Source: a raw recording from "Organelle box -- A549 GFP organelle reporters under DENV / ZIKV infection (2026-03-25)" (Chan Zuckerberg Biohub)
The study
Live human A549 lung adenocarcinoma cells, each well carrying one GFP-tagged organelle marker (NPM1, H2BC21, ACTB, SLC3A2 or G3BP1), were imaged in 3D every 6 h on a spinning-disk confocal, in two uninfected wells, a Dengue virus well and a Zika virus well.

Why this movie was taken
It is one of 9 fields from the Zika well (D4) with the SLC3A2 marker, part of a systematic collection to be compared with uninfected and Dengue fields; it was not chosen for any event. Left panel: SLC3A2-GFP, a plasma membrane marker, as a maximum projection that may not span the full cell depth (gamma 0.7, brightest parts can saturate). Right panel: label-free phase, one plane, reconstructed from brightfield. Scale 0.353 µm per pixel. Only 4 frames, at 0, 6, 12 and 18 h after the first; filming began a few hours after virus was added, exact time and dose not given. No channel shows which cells are infected. Cells can move, divide or detach unseen between frames. Bleaching, drift and focus were not corrected. Fields of one well may overlap and are not independent replicates.

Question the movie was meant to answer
In a well given Zika virus, do the membrane marker, cell shape, cell number or cell arrangement change over 18 h, and if so how?

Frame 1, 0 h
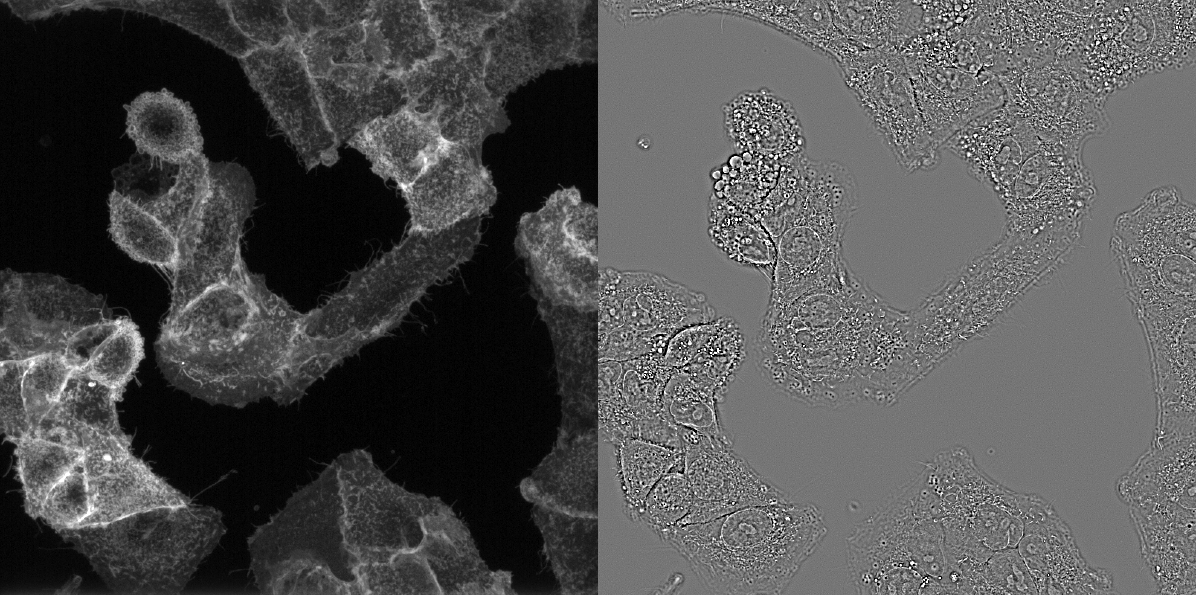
These A549 cells are lung adenocarcinoma cells that spread on the substrate, crawl and join into epithelial islands. GFP marks SLC3A2 (CD98hc), a single-pass glycoprotein that carries amino-acid transporters such as LAT1 to the surface and supports integrin signalling [PMC10562705], so it outlines membrane folds, protrusions and contacts. Zika virus is known to enter by endocytosis and replicate on ER membranes. In other work it can swell the ER into vacuoles and eventually kill cells [PMC6971992]; the experiment asks whether surface, shape, number or arrangement changes as infection could proceed.

At this point most cells are attached and well spread, with smooth nuclei and nucleoli visible in phase, and cells cover about 59% of the field. SLC3A2 is strongest where neighbouring membranes meet or overlap, and it fills fine surface projections and edge filopodia; its level differs between cells even within one island. A chain of elongated cells already bridges the central gap and touches the upper island, while the left, lower and right islands stand apart. At the chain's other end one cell has rounded up, covered in short protrusions; its dark centre probably reflects a cap above the projected planes. In phase its cytoplasm is packed with vesicles around a faint nucleus-like outline, which argues against mitosis. Just below it lies a SLC3A2-poor cell whose nucleus is still outlined. Large vesicles or blebs, up to about 4 µm across, line its free edge, and SLC3A2 traces their membranes. These neighbours are probably stressed, but similar vesicle-fringed cells occur in uninfected wells of this experiment, and infection is unmarked here, so the sight alone does not point to Zika.

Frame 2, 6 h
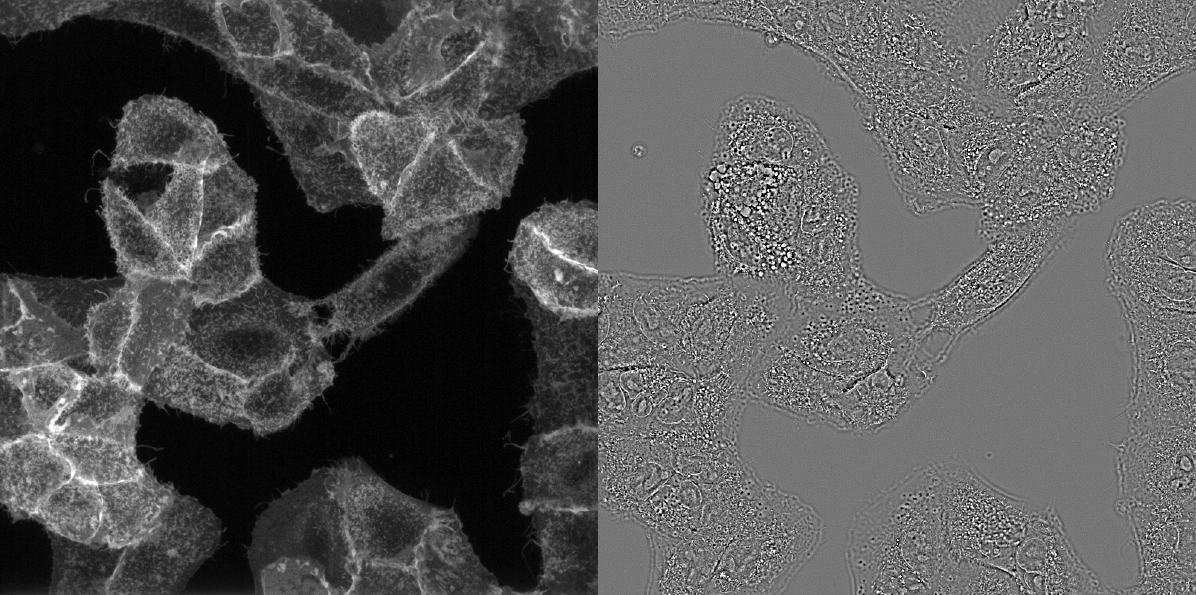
The A549 cells keep crawling, spreading and making contacts, with no general rounding or loss by 6 h; their cover of the field rises from about 59% to 68%. The central group and the left island have merged: spread cells now fill the gap between them, with SLC3A2-rich seams where membranes meet or overlap. The central group shows more outlines than before, through division, immigration or both, unseen between frames.

Where the round cell stood there is now a flattened cell with one visible nucleus. If it is the same cell, re-spreading argues against death and fits recovery or reattachment; no daughter pair marks a finished division there. The SLC3A2-poor patch below it persists, its signal well below its neighbours' but clearly above bare substrate, and phase shows it is full of vesicles. The vesicles now extend beneath or into brighter neighbours, so the stressed cell has not visibly detached; Zika-induced vacuolation remains only one possibility.

The elongated bridging cell keeps its body width, about 22 µm, and its contact with the upper island. At its other end the broad attachment to the central group, about 24 µm across before, is reduced to strands with gaps, probably retraction fibres under contractile tension as its neighbours rearrange.

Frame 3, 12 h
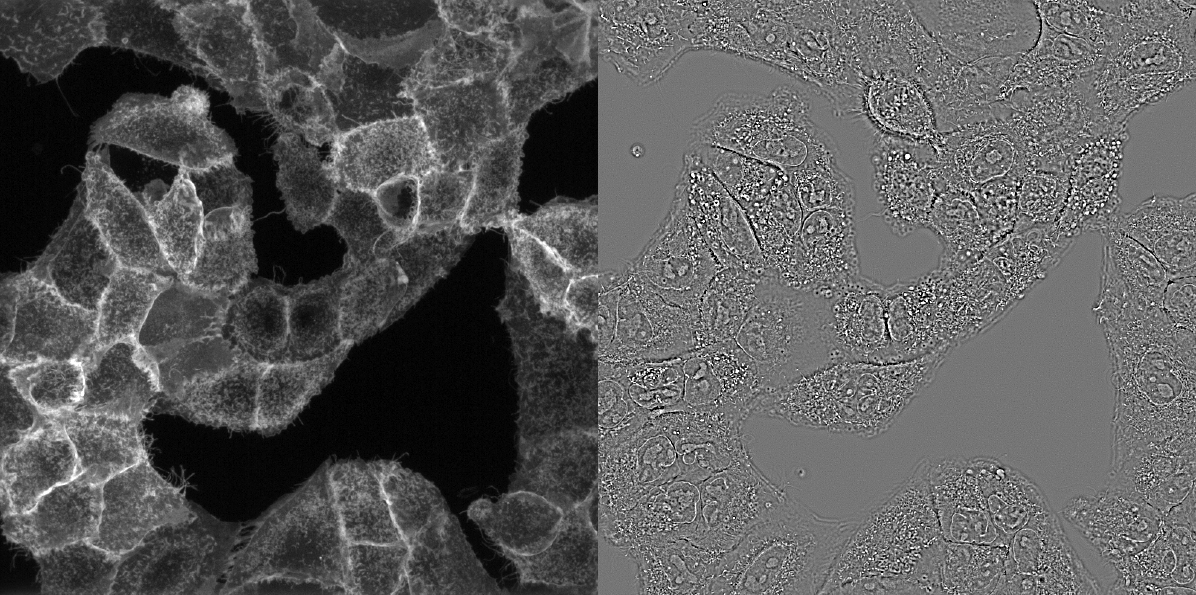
The A549 population is still closing gaps and probably proliferating, so no widespread cytopathic effect is visible by 12 h; cells now cover about 78% of the field. The main change is that the last separate islands have joined. The left and lower islands, apart at 6 h, now meet across a thin lamella crossed by short strands with slits between them, as in a contact still forming. The upper island also touches the right-hand one, and cells have spread along the central group's left flank, probably through crawling plus division.

Where one large cell lay in the lower part of the central group, two similar cells now sit side by side, with matching nuclei and a straight SLC3A2-bearing interface. They are probably its daughters, although mitosis itself fell between frames. The bridge to the upper island is broad again where it had been strands. It now contains more than one outline, so either the bridging cell re-spread or neighbours filled in beside it.

The SLC3A2-poor patch remains occupied in phase, but its large vesicles look fewer and smaller. That weakens the reading of a cell progressing steadily to death; partial recovery or covering by neighbours is possible. Elsewhere, one cell in the upper island has contracted to a thick-edged oval with fine fibres still attached, and a cell at that island's right edge looks vesicle-rich. Mitotic rounding, ordinary stress and infection cannot be separated here.

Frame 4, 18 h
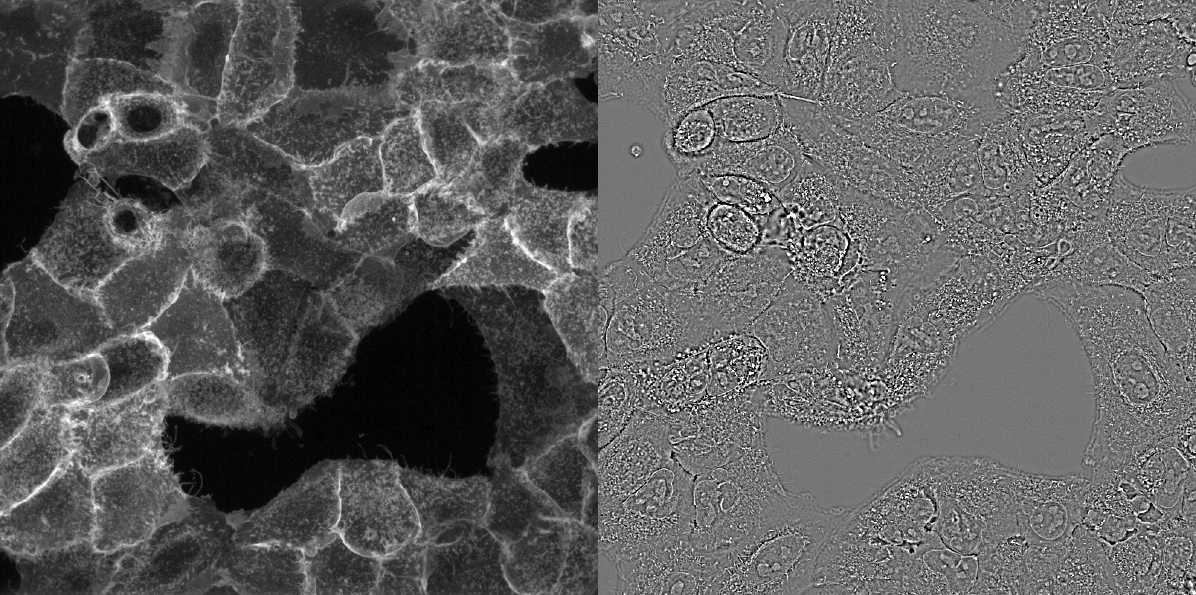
The A549 sheet is still closing: cells now cover about 88% of the field, the bare channel between the central group and upper island is filled, and the lower and right islands have joined broadly. The lower gap has shrunk from about 5,300 to 3,800 µm² as cells spread into it, with division probably contributing. The paired cells' deep, dark-centred shapes have given way to flatter SLC3A2 texture, as expected if daughters re-spread. The contracted upper-island cell is no longer distinguishable; flattened cells occupy its place, weakening the case that it was dying.

Against this, several thick, rounded cells now cluster along the central group's left side. Dark centres within their SLC3A2 rims probably mark caps outside the projection. In phase their interiors are granular, with neither a clear nucleus nor a chromosome plate, so mitosis is neither shown nor excluded; weakened adhesion, crowding or stress is possible. Among them a SLC3A2-poor, thick-edged cell still occupies roughly the place of the earlier dim patch, so if it is the same cell it has survived all 18 h. A bead-fringed, vesicle-rich pair with visible nuclei lies farther down the left island. Dark-centred rims and bead-fringed cells also occur in uninfected wells of this experiment, so this local rounding cannot be assigned to virus. By 18 h there is no widespread cell loss or general fall in SLC3A2, which agrees with other A549 work in which Zika-induced death was absent at 24 h and detected at 48 h [PMC6912272].

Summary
A549 cells spread, crawl and probably divide, joining into one epithelial sheet. SLC3A2, the CD98 heavy chain, sits across their plasma membranes and appears strongest where neighbouring membranes meet, overlap or stand upright. At 0 h a chain of elongated cells links the central group to the upper island, while the left, lower and right islands stand apart; one vesicle-packed round cell sits beside a vesicle-fringed, SLC3A2-poor cell. By 6 h the central and left islands have merged, a flattened cell occupies the round cell's position, and the bridging cell's lower junction is reduced to strands while its body keeps its width. By 12 h that junction is broad again, a probable daughter pair has appeared in the lower central group, and the left and lower islands and the upper and right islands have met. By 18 h the channel between central and upper groups has closed and the lower and right islands have joined. Cell cover rises from about 59% to 68, 78 and 88% of the field. Rounded, thick-rimmed cells cluster on the central group's left side at 18 h, but most of the sheet remains attached and spread.

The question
The movie answers partly. Arrangement changes clearly: islands merge and bare substrate shrinks. More outlines are visible by 12 and 18 h, suggesting more cells in the field, though division and immigration cannot be separated or counted reliably. Shape changes are local: rounding at 0 h, a junction thinned at 6 h and broad at 12 h, and clustered rounding at 18 h. SLC3A2 stays at surfaces and contacts; its median level over cells rises about a fifth by 6 h and then holds, so there is no general fall. There is no widespread cytopathic effect. Three uninfected fields gained 20 to 27 percentage points of cover over the same 18 h, against 29 here and 17 and 23 in two other Zika fields, so closure is not visibly slowed in this field. Uninfected fields also contain rounded, dark-centred and vesicle-fringed cells. A few fields with unmarked infection cannot exclude a subtle effect, so whether Zika altered any cell here is not answered. The window may also be early: other work found A549 death after Zika at 48 h but not 24 h [PMC6912272].

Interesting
1. The SLC3A2-poor cell region is packed with large vesicles at 0 and 6 h, but these look fewer and smaller at 12 h, and a dim, thick-edged cell is still there at 18 h. This could be reversible vacuolation, or neighbours covering a stressed cell. Confidence is high in the vesicles, low in recovery and in it being one cell throughout. Imaging every 10 minutes with ER, endolysosomal and viral-protein markers would test it.

2. Several neighbouring cells are rounded together at 18 h. This could reflect crowding, extrusion, weakened adhesion or infection spreading locally; uninfected fields show similar rounded cells. Confidence is moderate that the clustering is real, low in its cause. Full-depth stacks, caspase and mitotic markers, viral RNA staining and counts across all control fields would distinguish these.

3. Large, flat cells along the right island stay about three to four times dimmer than compact neighbours through 18 h. They may express less SLC3A2, or spread membrane more thinly under the projection. Confidence is high in the pattern, low in the cause. Measuring SLC3A2 against a uniform membrane dye, with antibody staining for total protein, would separate these.

